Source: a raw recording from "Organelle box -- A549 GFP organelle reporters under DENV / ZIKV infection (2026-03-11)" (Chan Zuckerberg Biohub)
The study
Live human A549 lung adenocarcinoma cells, each well carrying one GFP-tagged organelle marker (six markers in all), were imaged in 3D every 6 h on a spinning-disk confocal in two uninfected replicate wells, a Dengue virus well and a Zika virus well.

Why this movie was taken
It is one field of many in a systematic collection, not chosen for what it shows. With this marker there are 9 Zika fields (well D4), 9 Dengue fields (C4) and 17 uninfected fields (A4, B4). This field is from D4, given Zika virus. Left panel: GFP-tagged RPL36, a marker for ribosomes, as a maximum projection that may not span the full cell depth, gamma 0.7; the brightest parts can saturate. Right panel: label-free phase of the same field, one plane. 0.353 µm per pixel. Four frames, at 0, 6, 12 and 18 h after the first; filming began a few hours after virus was added, exact delay and dose not given. No channel reports which cells are infected. Cells can move, divide or detach unseen between frames. No correction for bleaching, drift or focus. Fields of one well may overlap and are not independent replicates.

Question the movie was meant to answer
Do the distribution or brightness of the RPL36 signal, or the cells' shape and number, change over 18 h in a Zika-virus well, and how does this compare with the uninfected wells?

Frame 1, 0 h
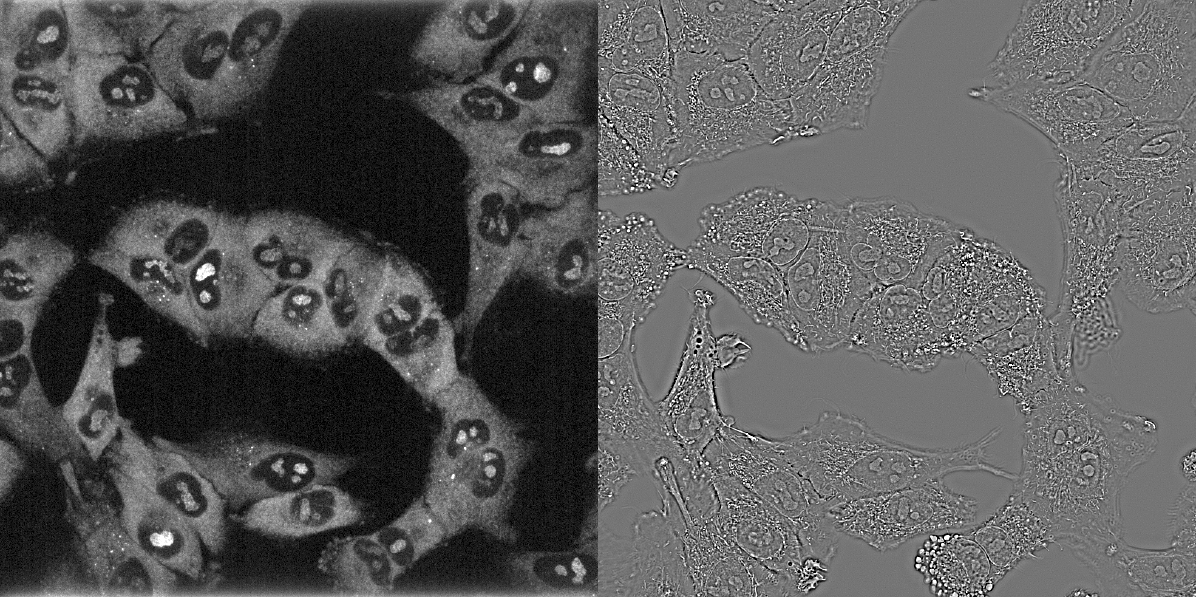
These A549 cells run a ribosome production line that tagged RPL36, a protein of the large (60S) subunit, lets us follow. RPL36 is made in the cytoplasm, imported into the nucleus and built into pre-60S particles in nucleoli; the particles are then exported to join the translating pool. Zika's positive-strand RNA genome depends on that pool, since host ribosomes, largely at the ER, make its polyprotein. The experiment asks whether exposure to virus shifts RPL36 between compartments, changes its amount, or costs the culture cells.

The line looks intact in most cells. RPL36 fills the cytoplasm fairly evenly, is sparse in the nucleoplasm and concentrates in nucleoli. Nucleoli differ between neighbours, from compact, bright bodies to dimmer, branched ones, which probably reflects differences in ribosome assembly, cell cycle stage or tag expression. One nucleus in the central island has almost no nucleolar RPL36, although phase shows well-formed nucleoli in it and the cytoplasm around it is as bright as its neighbours'; low tag expression alone fits that poorly. A few cells hold small cytoplasmic puncta of unknown identity, perhaps lysosomes or aggregates.

Most cells are flat and attached in epithelial islands that cover a little under 60% of the field, with open substrate to spread into. A cell at the lower edge carries a cluster of rounded blebs, and a narrow cell has small RPL36-poor vacuoles in its process. Either could be ordinary stress; nothing here identifies infected cells, and hours of exposure have already passed.

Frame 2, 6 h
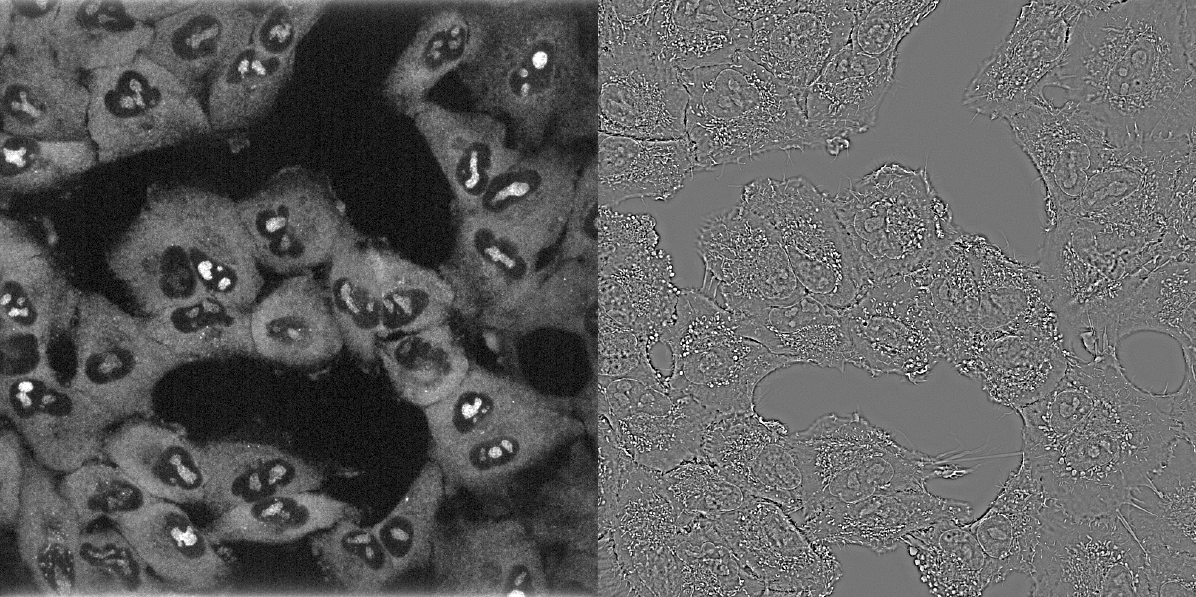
The epithelium is still spreading and moving as healthy A549 cells do. Cells have migrated into open substrate, raising cover from a little under 60% to about three quarters of the field, joining the left-hand group to the central island and shrinking the gap between them to small holes. The narrow vacuolated cell can no longer be recognised; a flat cell occupies its place, but 6 h is too long to say whether it spread or was replaced. The cell at the lower edge has fewer blebs, though a row remains along its free margin, and it is still attached, so that blebbing looks more like tolerated stress than death.

Most cells keep RPL36's cytoplasmic and nucleolar pattern, so ribosome assembly shows no obvious block. The nucleus with almost no nucleolar RPL36 still lies beside a bright one, probably the same pair as before, suggesting that such differences can last for hours. Two central cells are rounder, with hazier nuclei, perhaps because thicker cytoplasm overlies them in projection or they are nearing or leaving division. Nothing so far points specifically to Zika: uninfected fields expand in the same way over this interval.

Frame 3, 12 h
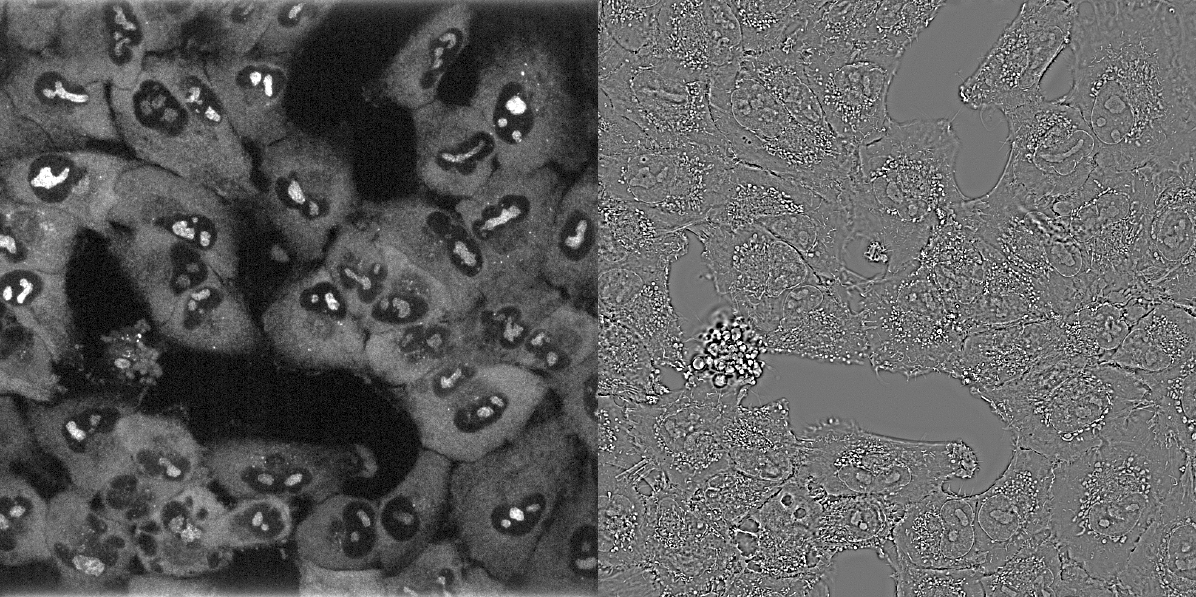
One cell has now died and, nearby, vacuoles mark stress, while the rest of the epithelium keeps expanding. Beside the remaining left-hand gap, a cell has broken into a cluster of blebs, with RPL36 left as fragments around one compact body, as expected of apoptosis or secondary lysis. It is probably the flat cell that stood there at 6 h, though its death was not filmed.

In the lower-left island, one cell now has several sharply outlined round compartments, roughly 3 to 7 µm across, in or beside its cytoplasm, and these exclude RPL36. Its neighbours also contain round RPL36-poor bodies, but phase shows no clear wall around them, so some may be nuclear lobes rather than vacuoles. Zika causes ER-derived vacuolation and a paraptosis-like death in other human cells (PMC6971992), so the vacuoles could be viral. Swollen endosomes, engulfed material or ordinary stress fit too. Four uninfected fields of the same age show small RPL36-poor bodies beside nuclei but no comparably vacuolated cell; that is suggestive, not proof.

Elsewhere, cells have closed much of the upper gap and nucleoli still concentrate RPL36, arguing against a general assembly block. The nucleus nearly lacking nucleolar RPL36 probably now shows faint nucleoli, so that difference may not be fixed.

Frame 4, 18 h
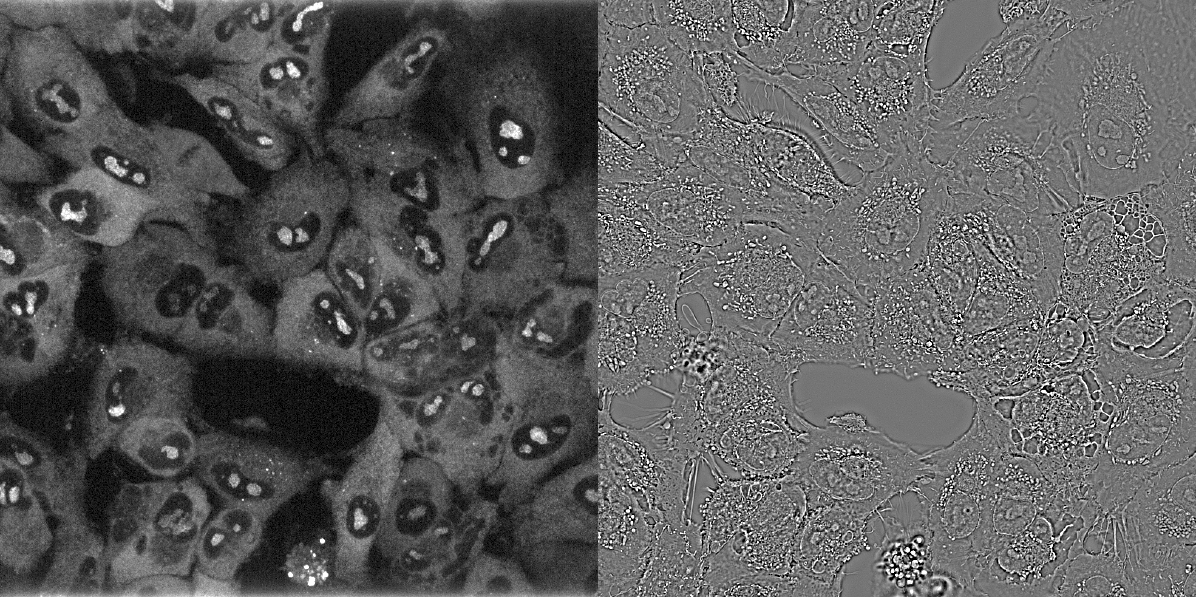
Vacuolated or shrunken cells now stand out on the right of the epithelium, and a second cell has died. Within 6 h, cells that looked ordinary at 12 h have gained round compartments, mostly a few micrometres wide, that exclude RPL36; in the clearest one they pack into a honeycomb in phase. A second has a ring of such compartments, and a third is flanked by wide RPL36-free crescents that could be vacuoles or clefts opened as it shrank from its neighbours. The honeycomb fits the ER-derived, paraptosis-like swelling described in Zika-infected cells elsewhere (PMC6971992), but swollen endosomes remain possible without an ER marker. In the lower-left island vacuoles are less prominent, so some may have resolved or their cells moved. At the lower edge, a rounded, blebbed cell holds RPL36 in bright fragments; its death was unfilmed, and whether it is the cell that blebbed at 0 h cannot be told. The earlier corpse has shrunk to debris.

Vacuolated cells still concentrate RPL36 in nucleoli, so there is no visible nucleolar collapse. The long-faint nucleus in the central island stays faint, and its neighbour has probably dimmed along with a spread, thinner-looking cytoplasm. Most cells keep spreading and closing gaps. The stress is patchy, as uneven infection would produce. Four uninfected fields of the same age show no honeycomb cell, which makes Zika more plausible without marking which cells are infected.

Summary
A549 cells make RPL36 in the cytoplasm, assemble it into pre-60S particles in nucleoli and export these to the translating pool, which Zika needs to make its polyprotein. At 0 h, RPL36 filled the cytoplasm and most nucleoli, and the cells formed islands with open substrate between them. By 6 h they had spread and joined, and an initially blebbing cell at the lower edge had fewer blebs and stayed attached. At 12 h one cell had broken into blebs, and a cell in the lower-left island had clear vacuoles that excluded RPL36. At 18 h several cells on the right were vacuolated or shrunken, one of them packed with a honeycomb, a second cell at the lower edge was dead, and vacuoles in the lower-left island were less prominent. Most cells still spread and closed gaps, and nucleoli, including those of vacuolated cells, kept RPL36. The system therefore shows patchy late stress without visible nucleolar collapse. Zika is a plausible cause, the more so because four uninfected fields lacked honeycomb cells, but this field does not demonstrate it.

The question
This movie answers the question partly. RPL36 keeps its cytoplasmic and nucleolar pattern in all four frames; the main redistribution is its exclusion from vacuoles at 12 and 18 h. Cytoplasmic RPL36 signal falls by roughly a fifth to a quarter over 18 h, but it also falls, by about 10 to 30%, in four uninfected fields. The dimming is therefore not specific to Zika and probably reflects spreading, bleaching or focus; a reliable nucleolar-to-cytoplasmic ratio was not obtained. Cell shape changes through spreading, vacuolation (12, 18 h) and two deaths (12, 18 h). Cover rises from about 57% to 81%; uninfected fields start sparser (38 to 45%) and also rise (64 to 76%), so there is no net loss of cover here. Nuclei in view do not visibly decline, though division, migration and loss cannot be separated. What sets this field apart from the four uninfected ones is vacuolation. A second Zika field also holds an abnormal, shrunken-looking cell with RPL36-free clefts and a clump of rounded cells at 18 h, but not the same honeycomb. Debris also occurs in uninfected fields, so two deaths mean little alone. These are few fields, one Zika well, and no infection marker.

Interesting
1. Vacuoles appear in groups of nearby cells within one 6 h interval. This could mean local viral spread or shared local stress. I am confident of the honeycomb vacuoles and of their absence from four uninfected fields, but not of their cause or membrane; some RPL36-free spaces may be clefts between cells. An ER or endosome marker with viral envelope or dsRNA staining, plus blind counts in all fields, would test it.

2. Vacuolated cells retain nucleolar RPL36, so their swelling may be a cytoplasmic failure that precedes or spares nucleolar function. This is of interest because Zika disrupts nucleoli in neural cells (PMC5709411). Retention is clear, but continued assembly is only a guess, because stalled particles would also stay. Nascent rRNA labelling and a puromycin translation assay could separate these.

3. Nucleolar RPL36 differs durably between cells. A large, flat cell at the upper right keeps bright, compact nucleoli from 0 to 18 h, while a central nucleus stays faint throughout, despite well-formed nucleoli in phase and bright cytoplasm at 0 h. Each is probably one cell followed throughout, so the difference may lie in ribosome production, not only in tag expression. Frequent imaging with a cell-cycle reporter, and fibrillarin and endogenous RPL36 staining, would test this.

